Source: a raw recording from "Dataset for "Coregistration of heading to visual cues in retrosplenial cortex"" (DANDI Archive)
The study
The authors image calcium activity in posterior dysgranular retrosplenial cortex of awake, head-fixed mice in a round, air-floated chamber with visual cues on its wall. They ask how this cortex relates the sense of heading to visual landmarks, imaging local excitatory neurons or incoming axons.

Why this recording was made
It is one of many, not chosen for what it shows, and may be uneventful. In a male Slc17a7-Cre mouse (SKKS095), axons from the anterodorsal thalamic nucleus carry GCaMP6s from a virus injected there (brighter when calcium rises); stray labelled cell bodies or dendrites may show. A motor turns wall and floor throughout, about 18 s per turn; full turns end at 18.5, 36.5 and 54.8 s. The wall pattern (stars and bars) repeats every 180 degrees; cue positions are not recorded. First rotation block, lit according to the protocol. Left: two-photon fluorescence. Right: dF/F against each pixel's 25th percentile in this clip (black -19.7%, white +202.2%). 150 frames, four raw frames averaged each, 0.4 s apart (0 to 59.6 s, assuming 10 raw frames/s; the file states about 20). Pixels 1.82 µm. Sideways motion was corrected; focus shifts remain and can change the whole field suddenly. The picture may be rotated or mirrored.

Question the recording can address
Does axon fluorescence change during rotation, where and when, and does any change relate to heading?

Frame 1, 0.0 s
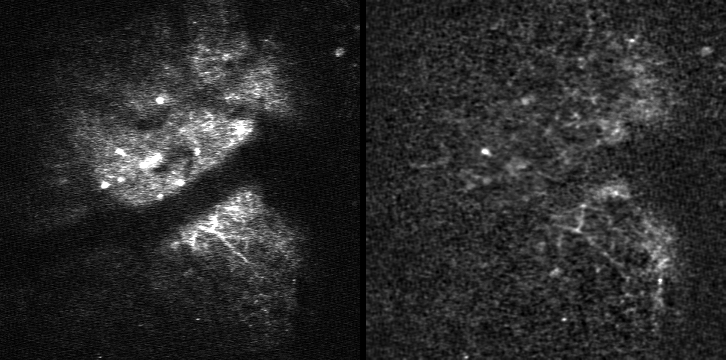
Axons from the anterodorsal thalamic nucleus spread through superficial retrosplenial cortex as a felt of fine fibres and boutons, with GCaMP6s reporting calcium that enters when they spike. In other work, many cells of this nucleus fire when the head points in one direction, driven by vestibular signals and anchored by visual landmarks. Here the mouse is head-fixed while the wall and floor turn, so vestibular input should report no turn while the landmarks sweep past. The recording tests whether the axons follow the cues. Because the pattern repeats every 180 degrees, a purely visual response could recur twice per turn, about every 9 s.

The labelled axons form two dense fields separated by a dark band, probably the shadow of a surface vessel. The round bright bodies in the upper field look too large for boutons and may be stray somata. The branching process in the lower field could be a dendrite or a thick axon.

At the start, calcium is modestly above baseline in parts of both fields, mainly on the side away from the somata, along the branching process, and strongly in one compact body. Activity is therefore patchy rather than uniform, but one frame cannot tie it to heading, and a slight focus offset could also brighten thin processes.

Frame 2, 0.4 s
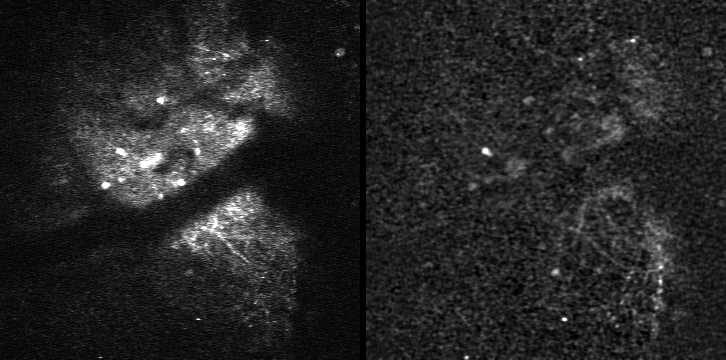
The axon felt loses much of its starting signal over this 0.4 s, and no new burst appears. In both fields together its average brightness falls from about 28% to 17% above baseline. GCaMP6s clearing calcium after earlier firing could produce such a fall, although a fading focus error could look similar.

The imaging plane is moving slightly in depth as well. The branching process in the lower field loses brightness and sharpness together, while a beaded row of boutons along that field's outer edge and a faint round body nearby become clearer. Calcium leaving a process would dim it without blurring it. The raised signal I noted along this process at 0.0 s is therefore weak evidence of activity.

The compact body in the upper field stays bright, consistent with sustained calcium or with a focus different from its baseline. The mouse's surroundings should have turned only about 8 degrees, too little to test heading or landmark tuning.

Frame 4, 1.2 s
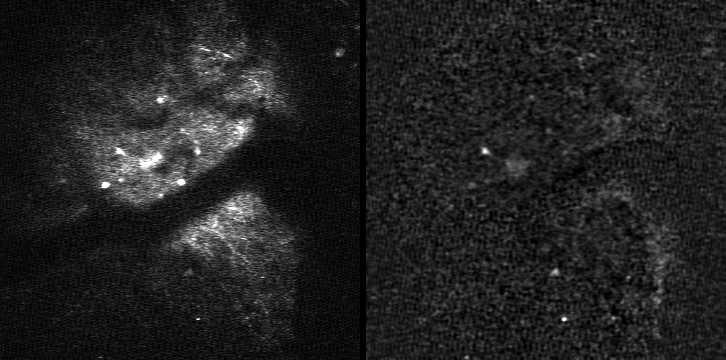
The axons settle toward baseline rather than firing a new burst, and the tissue is still moving through the imaging plane. The average signal of both fields falls to about 8% above baseline by 1.2 s, a smooth decline with a time constant near one second, as GCaMP6s would show after earlier firing. However, the beaded boutons blur as they dim, short fibres in the outermost part of the upper field sharpen, and the compact body and the faint body in the lower field change outline. Calcium alone would not do that, so a depth shift, probably from brain movement, contributes too; the movie cannot say how much each adds.

A soft patch beside the brightest cluster of the upper field stays modestly raised throughout, so it is not following the general fall. Sustained calcium or out-of-focus fluorescence could both explain it. The surroundings have turned only about 16 degrees more, so no link to heading can be drawn.

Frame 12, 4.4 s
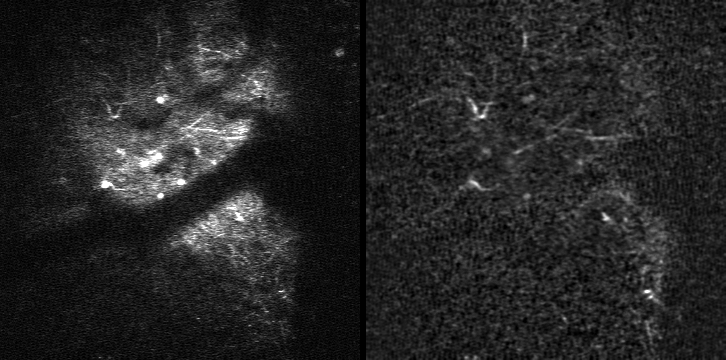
A set of branched processes fires together, the first convincing calcium event of the clip. They are near baseline at 2.4 s, light up across the upper field and at a few places in the lower field by 2.8 s, stay bright at 3.2 s, then fade unevenly by 4.4 s. A fast rise and decline over a second or more suits GCaMP6s, and the somata and short outer fibres keep their focus at onset, so a depth shift alone is unlikely. The V-shaped segment later changes outline and a new faint fibre extends from it, so some depth movement probably mixes into the decline.

The scattered segments rise in step while the surrounding axon felt hardly changes; the felt brightens to some 15 to 18% above baseline in both fields only at 4.0 to 4.4 s, when the processes are already fading. Their smooth, forking shapes suggest dendrites, perhaps the apical tuft of one stray labelled cortical neuron, though a thalamic axon arbor remains possible. The surroundings turned about 64 degrees over this interval. A single event cannot show tuning; recurrence about 9 or 18 s later would support a visual or heading link.

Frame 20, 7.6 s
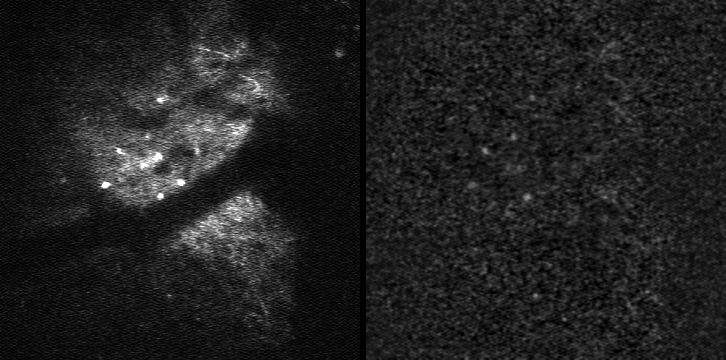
The branched processes return to baseline, and no comparable event replaces theirs. The V-shaped segment and long forking fibres keep much the same pattern as they weaken by 4.8 s and are nearly gone by 5.6 s. A sudden onset followed by about two seconds of fading fits GCaMP6s clearing calcium after a burst. Different fine fibres sharpen in the outermost upper field at 4.8 s as the V breaks up, so the tissue is probably also shifting in depth late in the decline.

The axon felt brightens again to roughly 15 to 19% above baseline at 6.0 to 6.4 s, in both fields at once, then settles. The dark band brightens slightly with it, so out-of-focus light or a small movement may contribute, and shared axonal calcium is not excluded. A round body beside the dark band also brightens at 5.6 to 6.4 s, then dims, while a bouton-like spot at the lower field's outer edge fades, returns at 6.4 s and is gone by 7.2 s. The felt is almost uniformly quiet by 7.6 s, although the surroundings turned another 63 degrees or so. The half-turn test of the earlier event falls near 12 s, so heading remains untested.

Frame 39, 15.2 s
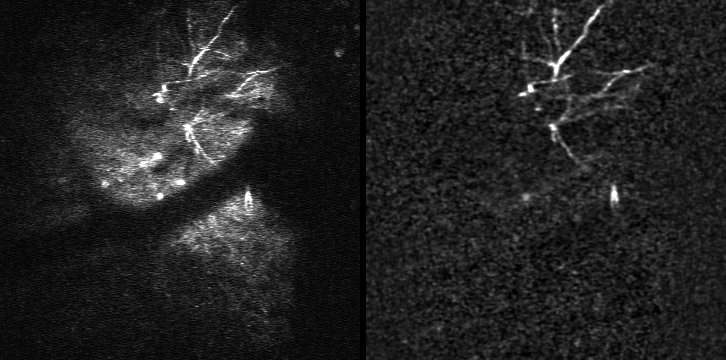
A branched arbor in the upper field brightens abruptly between 14.4 and 15.2 s, far more than the surrounding axon felt. Its thick, smooth, forking branches look more like dendrites of a stray labelled cortical neuron than thalamic axons. Synchronous brightening would fit a burst spreading calcium through one cell. A short forked segment across the dark band lights up too, perhaps part of the same cell. However, the short outer fibre and some round bodies blur or dim, so a depth shift has probably helped bring these branches into view.

Earlier, a lower-field arbor has its own transient. A compact node, a straight process and a branch beside the dark band begin to rise at 10.0 s, peak together at 10.4 to 10.8 s and lose most of their signal by about 12.8 s, as GCaMP6s clears calcium. Other segments beside them brighten and fade out of step, although they lie close by, so some focus drift is mixed in.

The upper-field processes of 2.8 s do not visibly recur near 12 s, weakening a half-turn response. The new event's onset comes about 235 degrees after theirs, and the axon felt itself shows no heading signal.

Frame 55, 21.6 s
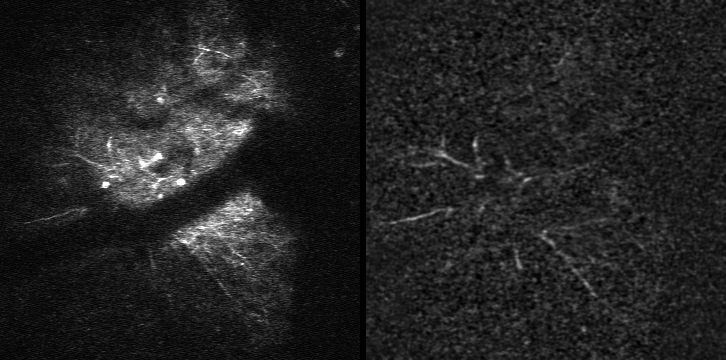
The branched arbor completes one shared calcium transient: it strengthens slightly to about 16 s, dims together from 16.8 to 17.2 s, and is nearly gone by 20.4 s. The forked segment across the dark band follows the same course, which supports its belonging to the same cell. Because most round bodies keep their focus during this decline, calcium clearance now explains it better than depth drift, and I would give focus less weight in the 15.2 s event. A time constant of about two seconds suits GCaMP6s after a burst, perhaps with some continued firing.

A kinked, forking process in the lower field, close to the dark band, lights up within 0.4 s at 18.8 s and fades over about a second. It rises while the arbor is falling, so it is probably another neurite firing separately. By 21.6 s, other branches light up beside the somata, beyond the upper field and across the lower field, probably another cell's dendrites, though some focus change may contribute.

This onset falls about one turn after the 2.8 s event, but the branches are in different places, so it is not a repeat of that response. The axon felt brightens by only some 10 to 15% as these branches appear.

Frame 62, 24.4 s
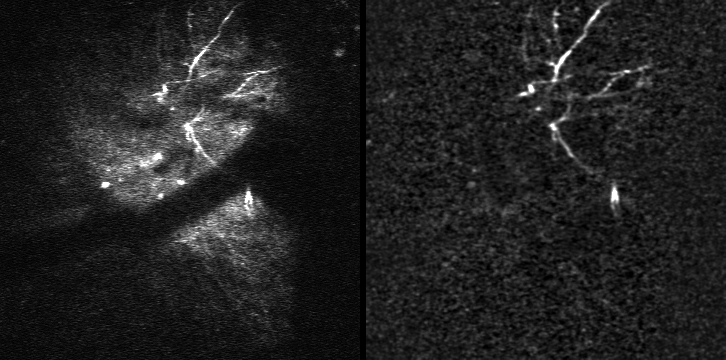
A branched arbor in the upper field fires a strong, shared calcium transient: it is barely traceable at 23.2 s, bright throughout by 23.6 s and still bright at 24.4 s. The forked segment across the dark band rises with it. This is probably the arbor seen at 15.2 s, so one labelled cell, likely cortical, has burst twice. The round bodies stay in focus at onset, favouring calcium, although several dim by 24.4 s, so some depth shift probably follows.

The branches seen at 21.6 s fade within 0.4 to 0.8 s, while a different stretch of the straight lower-field process stands out by 22.4 to 23.2 s. That suggests focus contributed more than I allowed.

The two arbor onsets lie about 8.4 to 9.6 s apart, near a half turn. This hints at a response to the repeating cues, but no matching event was noted near 5 s. Recurrence near 32 to 33 s would strengthen the link. The axon felt shows no comparable response.

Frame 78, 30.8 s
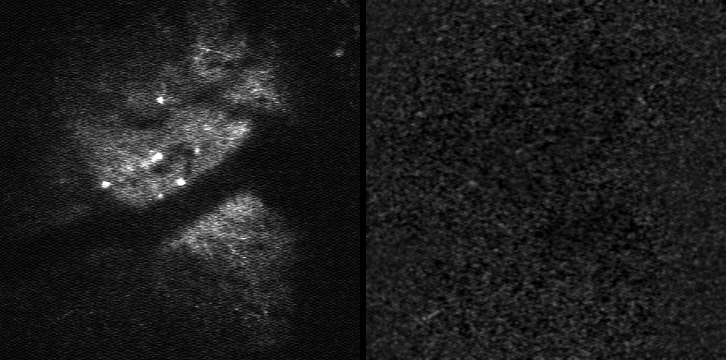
The bursting arbor holds its calcium signal for about two seconds, then clears it over several more. Its main branches and the forked segment across the dark band are still strong at 25.6 s, have lost about half their signal by about 27 s, remain traceable to 28.8 s and are gone by 30.8 s. Branches and segment fade with the same time constant of about two seconds, as they did after 16 s, which again suits GCaMP6s clearing calcium throughout one cell. The round bodies regain brightness as the arbor fades, so a return toward the usual imaging plane may remove some of it from view.

Other branches show faintly during this decline. Forks beyond the somata, where some branches fired at 2.8 s, glow weakly at 25.2 to 26.4 s. At 28.8 s fine forks and a long thin fibre appear in the upper field, then largely vanish by 29.6 s. That fibre and a short two-armed segment near the somata lie where pieces of the 2.8 s set lay. The same cell could be weakly active again, but such a quick replacement also fits passing focus.

The axon felt is almost flat at 30.8 s, although the surroundings have turned roughly another 126 degrees. The arbor's half-turn test at 32 to 33 s is still to come.

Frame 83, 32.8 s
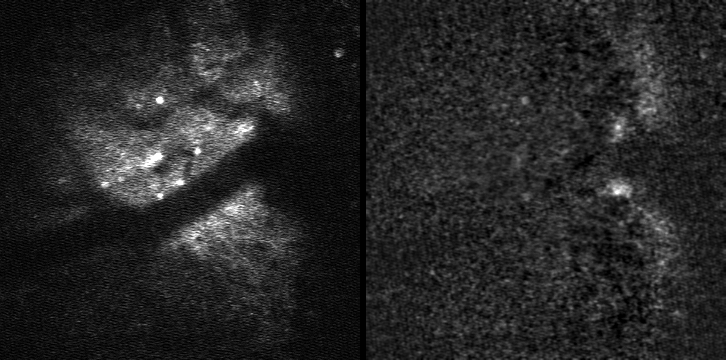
The axons show no convincing calcium response here; instead, the tissue appears to move abruptly after more than a second of quiet. Both fields stay near baseline until 32.0 s. By 32.4 s, fluorescence rises along their outer margins and at the corners facing each other across the dark band, and it is stronger still at 32.8 s. At the same time the short outer fibre disappears, two round bodies near the band dim, and others grow brighter or larger. Calcium would not redraw so many structures together, so the brain has probably shifted in depth, perhaps as the mouse moved. The margins may brighten because labelled tissue shifts relative to the overlying vessel's shadow, although some axonal activity could be hidden within this.

The bursting arbor does not visibly recur by 32.8 s, close to its half-turn test, weakening the repeating-cue idea. The changed plane could hide a burst after 32.0 s, so the test is not clean.

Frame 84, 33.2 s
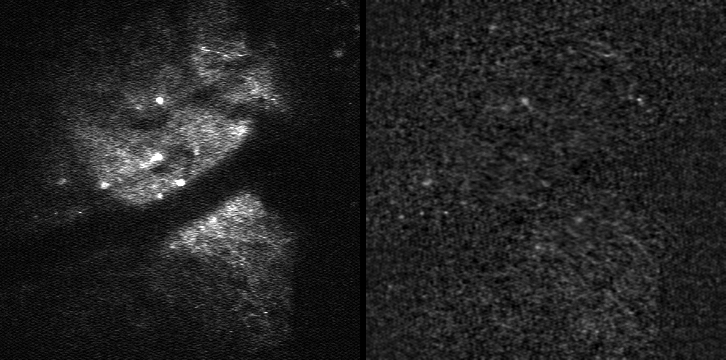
The tissue moves back toward its usual imaging plane, and the axons show no burst. The raised signal along both fields' outer margins and at the facing corners across the dark band vanishes within 0.4 s, faster than GCaMP6s normally clears calcium. The short outer fibre returns as this happens, and a round body beside the band brightens while another in the upper field dims. This supports a brief brain movement as the main cause of the margin brightening at 32.0 to 32.8 s. Small remaining bright spots, including a faint round body outside the upper field, suggest that the plane is not fully restored.

The bursting arbor and its segment across the band stay invisible. Its earlier signals lasted about two seconds or more, so a similar burst hidden by the movement should still show. The half-turn test is therefore cleaner than I said, and it weakens a reliable response to the repeating cues. It is also near one full turn after the arbor's first burst, although a slightly later onset remains possible.

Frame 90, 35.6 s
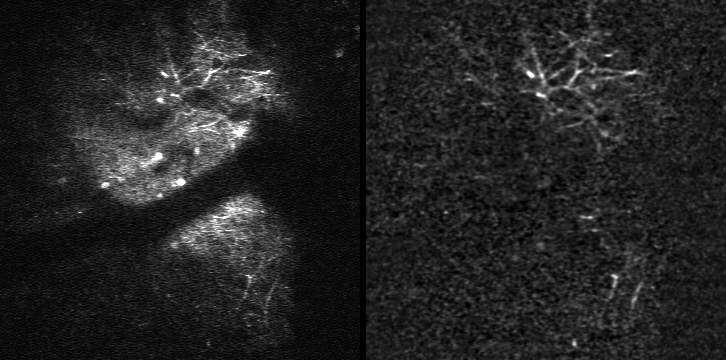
A branched arbor across the upper field lights up within 0.4 s, after two seconds with no broad calcium event. Its smooth branches fan out from a common region near the somata, so they look like dendrites of a stray cortical neuron. Such synchrony suits a burst carrying calcium through one cell. However, the tissue also shifts depth: a round body beside the arbor changes outline, another appears next to it, and the short outer fibres that had stayed sharp since 33.6 s are redrawn. The larger bodies near the dark band hold steady, so calcium probably mixes with focus; a decline over seconds would favour calcium.

Two straight processes in the lower field brighten too, perhaps from the same cell or a co-active one. This is most likely not the arbor that burst at 15.2 and 23.6 s. Its branches follow different paths, the earlier thick trunk is missing, and the forked segment across the dark band stays dark. A second neuron is the simplest reading, though one cell cut at another depth cannot be excluded. The thalamic axon felt stays near baseline, showing no heading signal.

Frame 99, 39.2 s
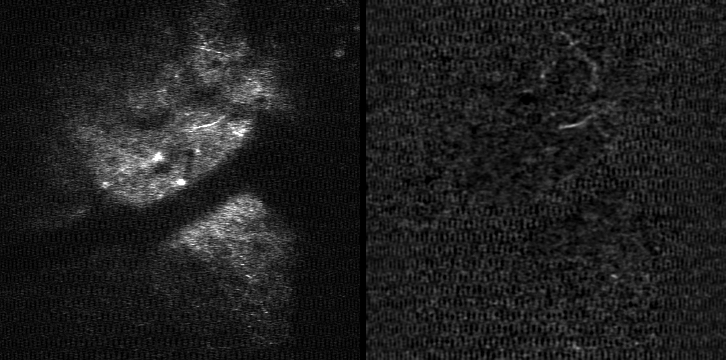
The arbor completes a shared calcium transient, as the 35.6 s note said a decline over seconds would indicate. Its branches strengthen to 36.0 s, then dim progressively until only a curved branch near the dark band and traces of the outer forks remain at 39.2 s. That pace suits GCaMP6s as calcium is cleared. Focus still changes which branches are seen: by 36.8 s the long side branch and compact spots near the common region fade while an outer crossing sharpens, and a small dip below baseline where one spot lay suggests it left the plane.

A short pair of segments across the dark band rises and falls with the arbor, and the straight lower-field processes follow a similar course. Both may belong to this cell or to a co-active neuron. The pair lies some 70 µm from the forked segment that accompanied the bursts of 15.2 and 23.6 s, which stays dark throughout. This further separates the present arbor from the earlier one.

The surroundings turn about 70 degrees, yet the thalamic axon felt shows no clear rise; growing patterned noise could hide weak changes.

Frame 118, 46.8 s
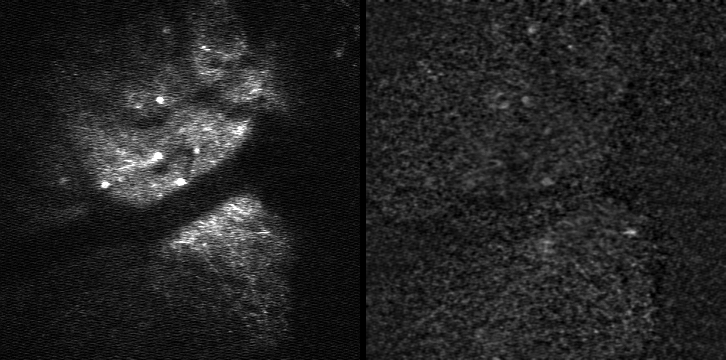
The arbor of 35.6 s fires again before its previous signal has fully faded. At 40.0 s its forks brighten within 0.4 s from the same common region and along the same branches, so this is very probably the same cell. It dims by 41.6 s and is gone by about 42.4 s, as expected when GCaMP6s clears calcium after a burst. The onset comes only 4.4 s after the last, roughly a quarter turn, which makes firing locked to heading or to the repeating cues less likely for this cell.

Across the dark band, the kinked process that fired at 18.8 s lights up again, rising from 40.4 s, peaking at 40.8 s and fading within two seconds. It lags the arbor slightly and fired without it before, so it may be a different neuron. Its two onsets lie about 70 degrees apart in heading.

A short process at the lower field's edge then brightens by 43.2 s, peaks near 44.4 s and declines by 46.8 s. Its steady position favours local calcium, perhaps in another neurite. By 45.6 to 46.8 s, round bodies and a ring-like outline emerge in the upper field as fine fibres fade, so the tissue is probably shifting in depth. The axon felt rises faintly and broadly at the same time; this could include axonal calcium, but it does not show heading tuning.

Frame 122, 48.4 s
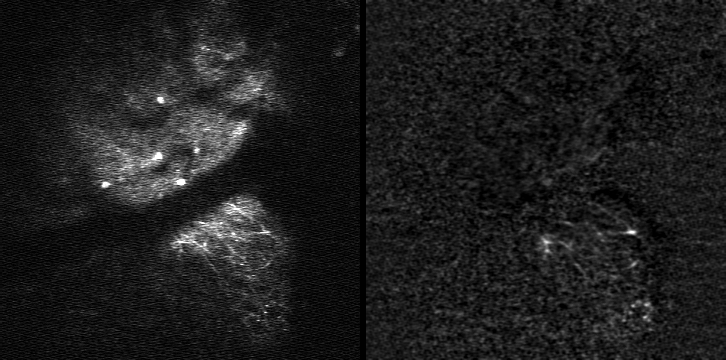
A branched arbor in the lower field brightens together within 0.4 s, at 47.2 s. Long smooth processes fan out from a compact bright node near the dark band, and a cluster of puncta lights up at the field's far end. The arbor stays bright to 48.0 s and is weaker, but still visible, at 48.4 s. This suits a burst loading calcium into one neuron's dendrites. The puncta could be its branches crossing the plane, or boutons of another cell.

The node, the straight process and the branch beside the dark band lie where the lower-field arbor of 10.4 s lay, so this is probably the same cell. Focus also contributes: the ring-like outline in the upper field becomes angular and fades, and the node and branches change shape between frames. The short edge process that peaked near 44.4 s now looks like part of a longer branch, so it may belong to this arbor.

The two onsets are almost exactly two turns apart, within about 12 degrees of heading. The node stayed quiet at the same angle in the turn between, near 28.8 s, so heading tuning is unsupported. The axon felt loses its rise of 46.8 s over the next second or two, first in the upper field, a pace that calcium or focus could explain.

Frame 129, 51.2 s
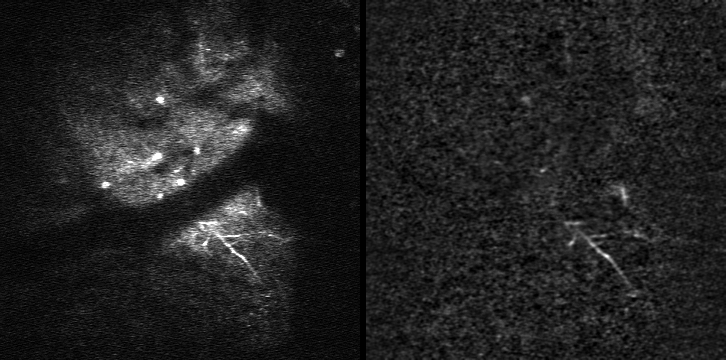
The lower-field arbor loses its calcium signal over about two seconds, as expected when GCaMP6s clears calcium after a burst. Its node and side branches weaken together from 48.4 to 49.6 s and are almost gone by 50.4 s, while the compact segment at the field's outer edge lasts longest. A dark rim along that edge also disappears by 50.4 s, so the tissue shifted and the decline is probably not calcium alone.

A different straight process with short side branches then appears faintly at 50.8 s and is strong by 51.2 s, along with a kinked segment at the field's corner. The smooth branches suggest another neuron's dendrite bursting. However, the fine mesh and distal puncta around it fade as it sharpens, so depth movement contributes; a decline over seconds would favour calcium.

The surroundings turn about 56 degrees. The thalamic axon felt dips just below baseline near 50 s and recovers to about 10 to 15% above it in both fields, within its usual range. These isolated dendrite-like events still provide no evidence of heading tuning.

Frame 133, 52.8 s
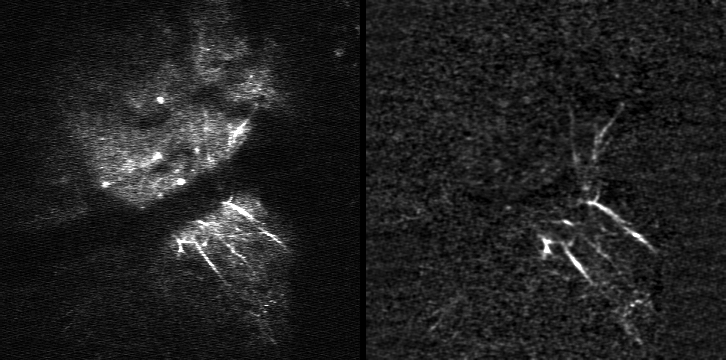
The lower-field arbor fires again, about 5 s after its last burst: several dendrite-like processes brighten in step between 52.0 and 52.8 s. A thick branch beside the dark band, a compact forked node and a straight process extending from it all appear by 52.4 s and strengthen. They lie where the branches of 10.4 and 47.2 s lay. Fainter branches diverge in the upper field by 52.8 s and seem to continue from the thick branch across the band, so one neuron's dendrites may span both fields. A burst loading GCaMP6s-expressing dendrites with calcium would fit. However, several round bodies dim or lose sharpness over the same frames, so the tissue is also shifting in depth and bringing some branches into view; a shared decline over seconds would favour calcium.

The straight process of 51.2 s dims by 51.6 s, partly returns at 52.0 s and then fades as its neighbours strengthen, so I now read it more as passing focus than as a single burst.

The new onset falls about 100 degrees of rotation after the last, near neither a half nor a full turn, so this cell's firing is not locked to one heading or to the repeating cues. The thalamic axon felt again rises by only some 10 to 17%.

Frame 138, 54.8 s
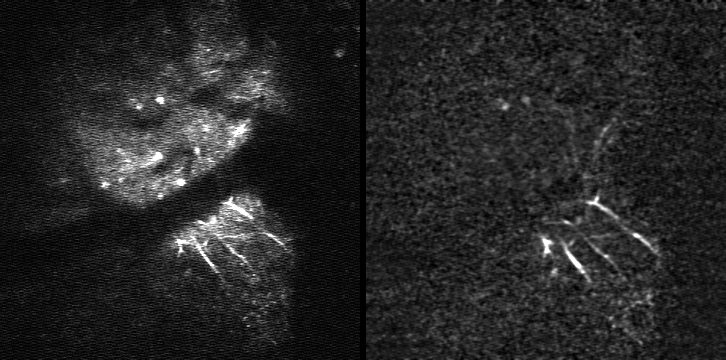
The dendrite-like arbor holds its calcium for two seconds in the lower field while it weakens across the band. The thick branch beside the dark band, the forked node and the straight process stay near their peak to 54.8 s, whereas the branches across the band weaken by 54.0 to 54.4 s. Their sustained common signal favours a burst, perhaps with continued firing, over passing focus, so I would give calcium more weight than at 52.8 s.

Depth still changes what is visible. The far end of the lower field loses its long process after 53.6 s, a curved branch shows in the upper field at 54.0 s and nearly vanishes by 54.4 s, and the thick branch looks interrupted. By 54.8 s two round bodies in the upper field brighten and fine lower branches reappear, as another small shift would explain, though local calcium could contribute.

The axon felt brightens broadly at 54.8 s, to some 15 to 20% above baseline in both fields, one of its largest rises. Haze from the arbor, movement or shared axonal calcium could each explain it. The third turn ends here, and at this angle the felt stood near 10% at 18.4 s and near baseline at 36.8 s, so the rise does not repeat with heading. Weak or mixed tuning in individual boutons could still be hidden.

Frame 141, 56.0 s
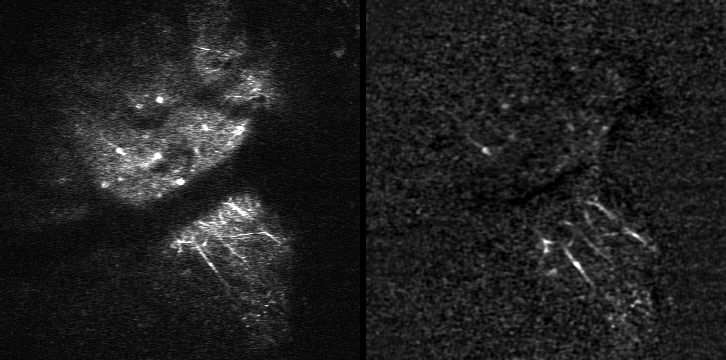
The dendrite-like arbor in the lower field now loses its calcium more evenly, about three seconds after it lit up. The thick branch beside the dark band, the forked node and the straight process are still strong at 55.2 s, then weaken together to 56.0 s while remaining traceable. The branches across the band fade to traces over the same time. This is the shared decline over seconds that the 52.8 s note said would favour calcium, and it suits GCaMP6s clearing after a burst.

Depth still shifts underneath. A cross-branch meeting the thick branch becomes clearer at 55.2 s, and from 55.6 s a round body with a fine tail appears in the upper field as fluorescence along its margin beside the band falls below baseline. That margin change suggests tissue moving relative to the vessel's shadow, so the round body is probably coming into focus, though local calcium could contribute.

The thalamic axon felt loses most of its broad rise of 54.8 s by 56.0 s, returning close to baseline in the upper field first. The fourth turn has covered only about 24 degrees.

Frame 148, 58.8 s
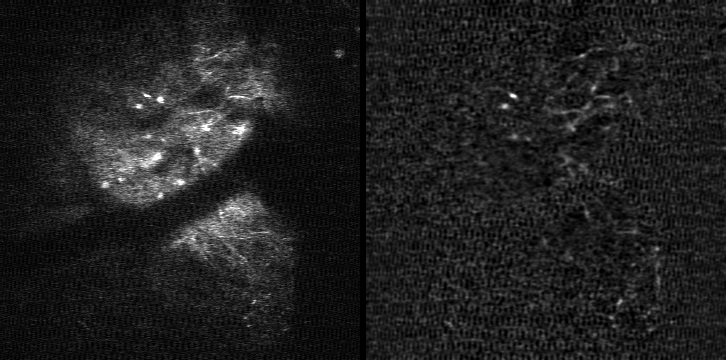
The lower-field arbor finishes clearing its calcium, and other branches then emerge in the upper field. The thick branch, forked node and straight process weaken together from 56.4 s, are faint by 57.6 s and are nearly gone by 58.0 s. A decline over several seconds confirms that calcium dominated this event.

Upper-field branches appear at 58.0 s and become a forked network by 58.8 s, with a short segment across the dark band. They follow neither the arbor of 15.2 and 23.6 s nor that of 35.6 and 40.0 s. Focus clearly contributes: the tailed round body of 56.0 s disappears as a compact body sharpens beside another, and the field's margin darkens briefly. A shared decline over seconds would favour calcium.

Branches also appeared about 55 to 80 degrees into a turn at 2.8, 21.6 and 40.0 s. These are different sets of branches in different places, so the similar angles do not amount to one cell repeating a response. The thalamic axon felt still shows no clear rise; stronger patterned noise could hide weak changes.

